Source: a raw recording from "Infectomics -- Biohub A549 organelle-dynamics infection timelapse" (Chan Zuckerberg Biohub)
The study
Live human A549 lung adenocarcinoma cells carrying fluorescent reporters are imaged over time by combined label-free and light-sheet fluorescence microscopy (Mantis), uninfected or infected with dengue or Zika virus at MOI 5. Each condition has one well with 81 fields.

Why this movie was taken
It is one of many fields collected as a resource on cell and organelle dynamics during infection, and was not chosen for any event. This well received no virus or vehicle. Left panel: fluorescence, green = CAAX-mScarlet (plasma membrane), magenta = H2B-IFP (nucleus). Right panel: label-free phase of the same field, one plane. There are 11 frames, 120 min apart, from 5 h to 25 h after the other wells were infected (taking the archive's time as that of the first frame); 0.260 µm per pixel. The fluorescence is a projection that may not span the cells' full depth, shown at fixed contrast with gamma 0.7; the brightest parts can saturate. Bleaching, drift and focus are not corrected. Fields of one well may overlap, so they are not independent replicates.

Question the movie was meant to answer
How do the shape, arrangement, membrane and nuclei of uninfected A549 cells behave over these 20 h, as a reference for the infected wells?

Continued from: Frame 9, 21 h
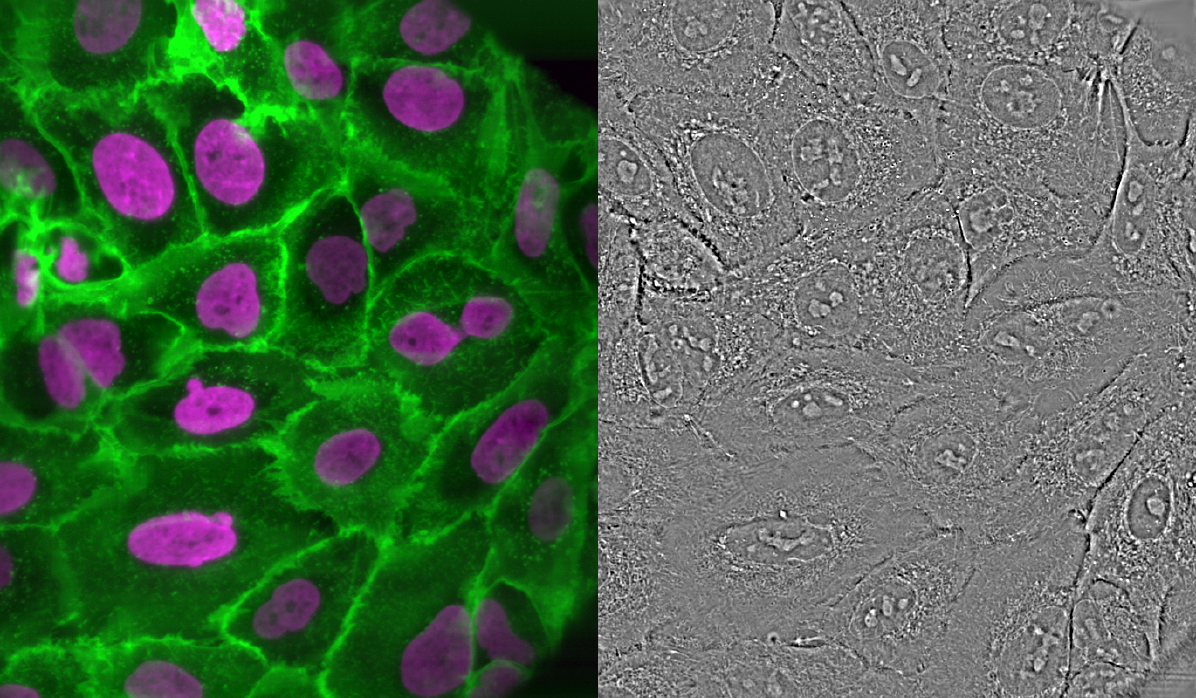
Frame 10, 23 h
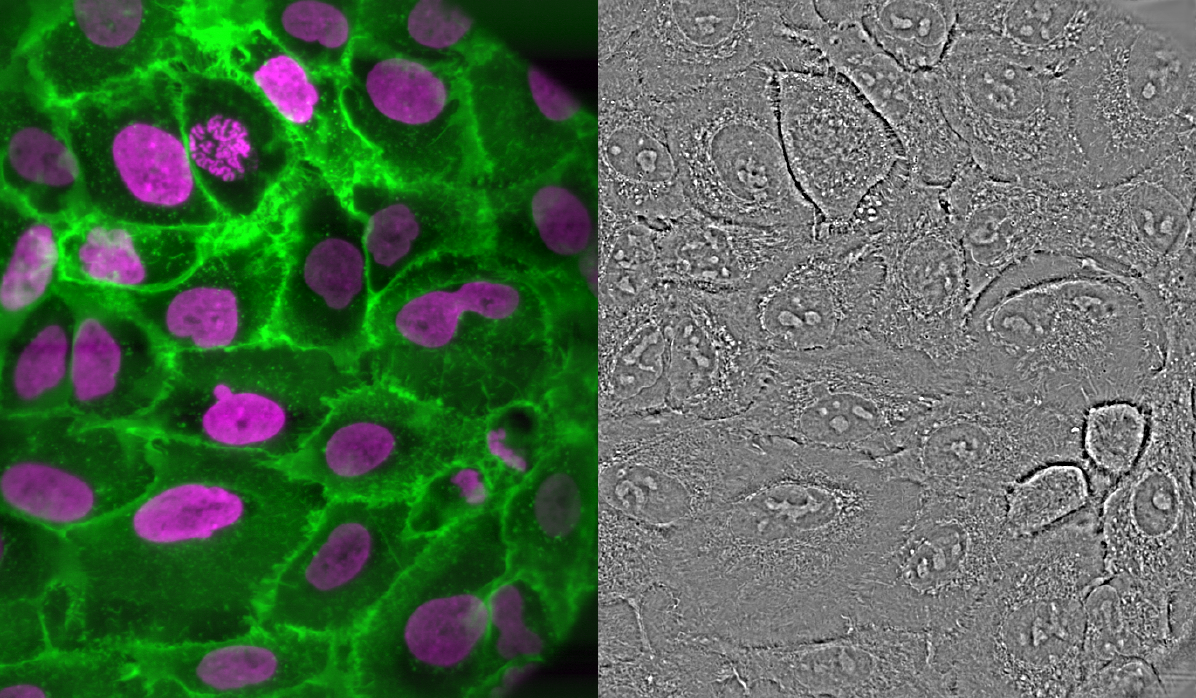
Two more cells are dividing, and the earlier left-hand divisions look secure. In the upper-left sheet, an interphase nucleus with nucleoli at 21 h has become a tangle of separate, condensed H2B threads, while phase shows no nucleoli or clear nuclear edge. This fits late prophase or early prometaphase, around nuclear envelope breakdown. Its thick phase rim suggests the cortex is contracting and the cell rounding, though its outline is still angular.

At the lower right, an elongated interphase cell has been replaced by two adjoining rounded cells with bright rims and small H2B patches, probably daughters just after division.

On the left, the small, irregular nuclei of 21 h have enlarged, one still lobed, and nucleoli are visible, consistent with decondensation and nuclear regrowth. Below, CAAX now clearly separates the two pressed nuclei, which favours two cells over overlap.

The dumbbell keeps its length of about 33 µm while its neck widens from about 4 to 6 µm, so the thinning at 21 h was reversible and not the start of separation. The upper budded nucleus keeps its bud.

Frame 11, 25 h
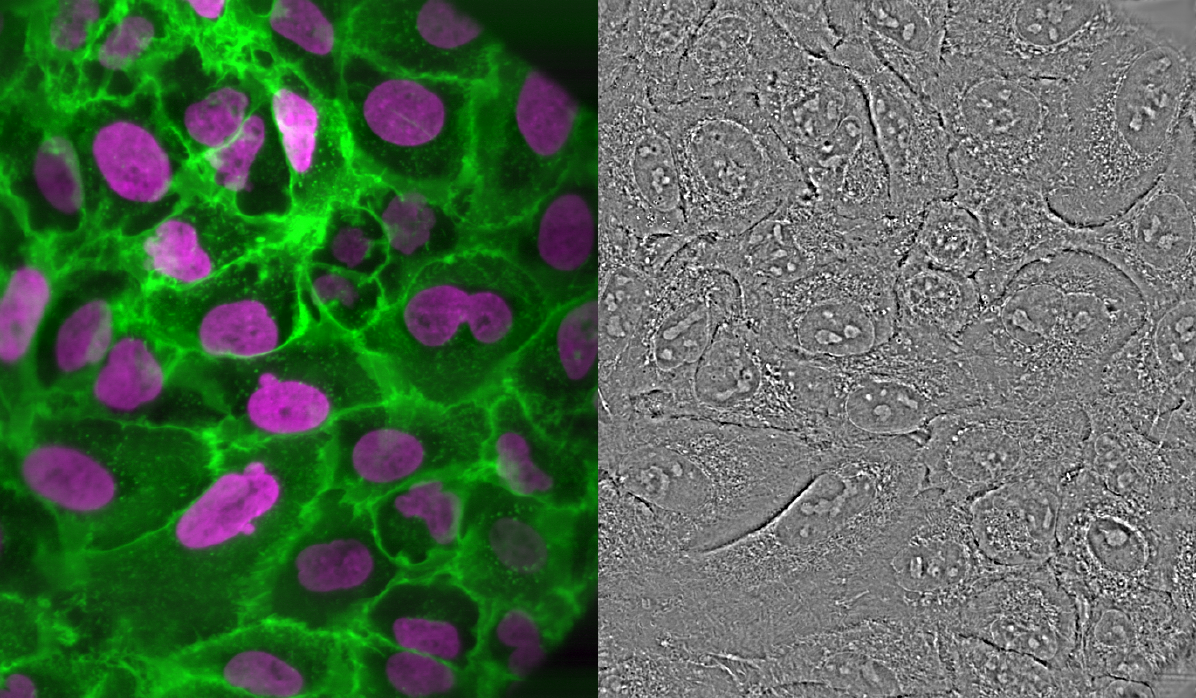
The dividing cells finish mitosis and rejoin the sheet. Where chromatin was condensed into threads at 23 h, two irregular, decondensed nuclei now touch, with nucleoli in phase, so mitosis and flattening probably took under 2 h. The lower-right rounded pair has also respread with re-formed nucleoli, supporting division over death, although both nuclei are still bent or lobed.

Two more divisions have probably fallen entirely between frames. Near the centre, one interphase nucleus has been replaced by two small, dim ones, about 70 µm² each, in their own CAAX-bounded compartments. At the lower right, two nuclei of about 165 µm² each lie where one of about 330 µm² was. Together they carry nearly the same H2B as the single nucleus did, as a division predicts and an incoming neighbour would not.

The dumbbell shortens to about 28 µm and a notched shape, still joined by a broad neck. The lower budded nucleus shows its buds again beside a thick, straight cell edge in phase, probably from local contraction. Thus the uninfected baseline includes continual rearrangement, division and persistent nuclear irregularities, with no clear death in the later frames.

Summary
These uninfected A549 cells form a motile epithelial sheet in which protrusion, contraction and changing contacts make room for division. At 5 h the sheet was open and ragged, with one mitotic cell. From 7 to 15 h cells traded places: a gap beside the central cell closed by 11 h, and strained attachments elsewhere were released by 13 h. Two round bodies resting on the sheet each gave way to a spread cell with an interphase nucleus (at 7 h, and at 13 to 15 h), so they were probably living, rounded cells that settled into it. No mitotic figure was seen from 7 to 15 h, though divisions could fall between frames. Nuclei flattened or bent against CAAX-rich borders and later rounded again, as expected if tension or crowding loads them.

From 17 h division became prominent. Probable daughter pairs appeared at the upper right (17 h) and on the left (19 and 21 h). At 23 h one cell was in prophase or prometaphase and a rounded pair lay at the lower right; both had respread by 25 h, when two more probable pairs appeared. Nuclei in view, counting partial ones, rose from about 25 to nearly 40, and by 21–25 h the sheet was more continuous, with better-defined borders. Dumbbell and budded nuclei persisted.

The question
The movie answers it partly. It shows clearly that uninfected cells stay spread and viable while exchanging neighbours (5, 11 and 15 h), build a more continuous sheet (21 and 25 h), and round, divide and respread (17–25 h). An overlapping field of the same well shows the left-hand cell at 19 h as a single sphere with condensed chromatin, so the blebbing pair there was mitotic, not apoptotic. Rounding, cortical blebbing, lobed nuclei and micronucleus-like bodies thus occur without virus, and none alone indicates infection. Rates remain unclear: 2 h gaps hide mitosis and break lineages, cells cross the field edge, and imaging depth can make chromatin in rounded cells look small or absent. Death is not measured, and no cell clearly died. H2B in a persistent nucleus fell until about 15 h and then held steady, which may be bleaching. One field cannot show the well's variability.

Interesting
1. The dumbbell nucleus bends and changes length between about 27 and 33 µm from 5 to 25 h without separating, with decondensed chromatin. Its neck thins to about 4 µm at 21 h and recovers to 8 µm by 25 h, so even the strongest stretch was reversible. That width favours a restitution nucleus after failed division over a thin chromatin bridge. I am fairly sure it is one joined nucleus, unsure of its origin. Three-dimensional imaging, lamin staining and DNA-content measurement would test this.

2. Two lower nuclei keep buds for most of the movie, although these sometimes fade from view. They could be envelope herniations or incorporated chromosome fragments; in another human tumour line, interphase buds form through breaks in lamin B1 (PMC3206950). Persistence is fairly certain, mechanism is not. Lamin B1, centromere and γH2AX staining, plus an NLS reporter for rupture, would help.

3. Probable divisions cluster after 17 h as this field fills. Other fields of the same well show mitotic figures or rounded daughter pairs at 11, 13 and 15 h, so a shared, well-wide wave is unlikely and the cluster may be chance or local history. Confidence is low with so few events. FUCCI imaging every 5–10 min across independent wells at several seeding densities, with cells tracked, would distinguish these.

